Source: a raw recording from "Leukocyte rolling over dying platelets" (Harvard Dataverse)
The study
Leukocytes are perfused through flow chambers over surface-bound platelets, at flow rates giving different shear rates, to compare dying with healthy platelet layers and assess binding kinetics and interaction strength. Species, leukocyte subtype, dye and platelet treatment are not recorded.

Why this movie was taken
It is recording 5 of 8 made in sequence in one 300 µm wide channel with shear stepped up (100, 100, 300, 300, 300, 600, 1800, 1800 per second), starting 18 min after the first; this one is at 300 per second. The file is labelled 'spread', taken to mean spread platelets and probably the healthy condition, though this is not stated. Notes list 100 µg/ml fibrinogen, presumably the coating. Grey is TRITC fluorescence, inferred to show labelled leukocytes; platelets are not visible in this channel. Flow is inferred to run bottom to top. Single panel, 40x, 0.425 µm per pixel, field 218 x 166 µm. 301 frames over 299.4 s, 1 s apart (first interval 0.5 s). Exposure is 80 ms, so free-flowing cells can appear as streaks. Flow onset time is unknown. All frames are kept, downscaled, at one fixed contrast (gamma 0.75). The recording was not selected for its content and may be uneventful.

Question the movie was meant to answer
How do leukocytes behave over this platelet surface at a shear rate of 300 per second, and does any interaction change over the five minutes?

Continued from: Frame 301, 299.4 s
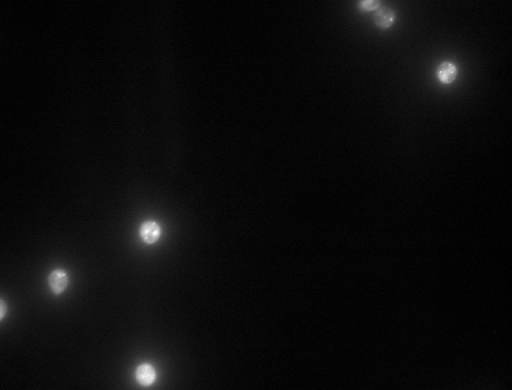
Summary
Leukocytes tether to the unseen platelet layer and roll, probably through PSGL-1 bonds to platelet P-selectin that form in front and break behind. Most rollers moved at about 0.5–5 µm/s, with spurts above 10 µm/s and rare one-second leaps of 24–44 µm (195.6, 250.5 and 290.4 s). The cells turned as they moved, but not without slip: their internal pattern came round about every 34–46 µm, against a labelled circumference of roughly 25–33 µm.

Grip rose and fell in individual cells. One leukocyte accelerated stepwise to 17 µm/s by 65.9 s, then slowed again. Another crept with a drawn-out upstream end, hopped about 23 µm by 90.8 s, then did so again at 104.8–110.8 s, probably as a rear hold failed and re-formed. A dim cell probably broke free briefly near 58.9 s.

Cells that met (69.9–72.9, 127.7–130.7, 197.6–201.6, 255.5–274.4 and 265.5–273.5 s) parted without lasting capture. New rollers kept arriving, irregularly, to the end. One leukocyte at the downstream edge stayed fixed throughout; no other was seen to arrest firmly.

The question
At 300 per second, leukocytes roll in a stop-and-go, reversible way. Individual grips change from second to second, but there was no sustained shift toward arrest or detachment over five minutes: the median one-second advance stayed at 1.4–1.8 µm in every minute. The movie answers this partly. Rolling is clear by 37.9 s, opposite speed changes under shared flow at 61.9–65.9 s favour local bonding, and near-arrest reverses at 87.8–90.8 and 153.7–158.7 s. The edge cell is fixed in every frame from 0.0 to 299.4 s, and a cell in the same place is still there throughout the next recording, at 600 per second.

A small trend could be missed, because few cells are in view and each soon leaves. Bond identity, platelet health and the effects of shear or dying platelets cannot be judged from this recording alone.

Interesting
1. Slow rollers draw out an upstream end, then hop and round up (90.8, 110.8 and 185.6 s). Elongation fell in 12 of 13 hops that followed slow rolling. At 277.4–282.4 s a punctum stayed anchored behind a nearly stopped cell, which ran on once it vanished. Membrane tethers or clustered rear bonds may store load until they fail; neutrophils pull such tethers on platelets, and speed up when one breaks (PMC8230032). I am fairly sure of the association, with exceptions (54.9, 75.8 s), but not of tethers. Fast imaging of a membrane dye, with P-selectin or PSGL-1 blockade, would test it.

2. Rolling speed differs greatly between cells: at 218.6–223.6 s, newcomers averaged 11–13 µm/s while established cells mostly kept to 1–3. Ligand density, leukocyte subtype or platelet patches could explain this. The difference is clear, its cause unknown. Tracking cells with PSGL-1 and subtype labels over imaged platelets would separate these.

3. Leukocytes in apparent contact repeatedly slow or sidestep, then separate; once the struck cell surged instead (265.5–267.5 s). Obstruction is likely and strong leukocyte–leukocyte adhesion unlikely, though brief L-selectin bonds remain possible. Comparing contact times with and without L-selectin blockade would test this.

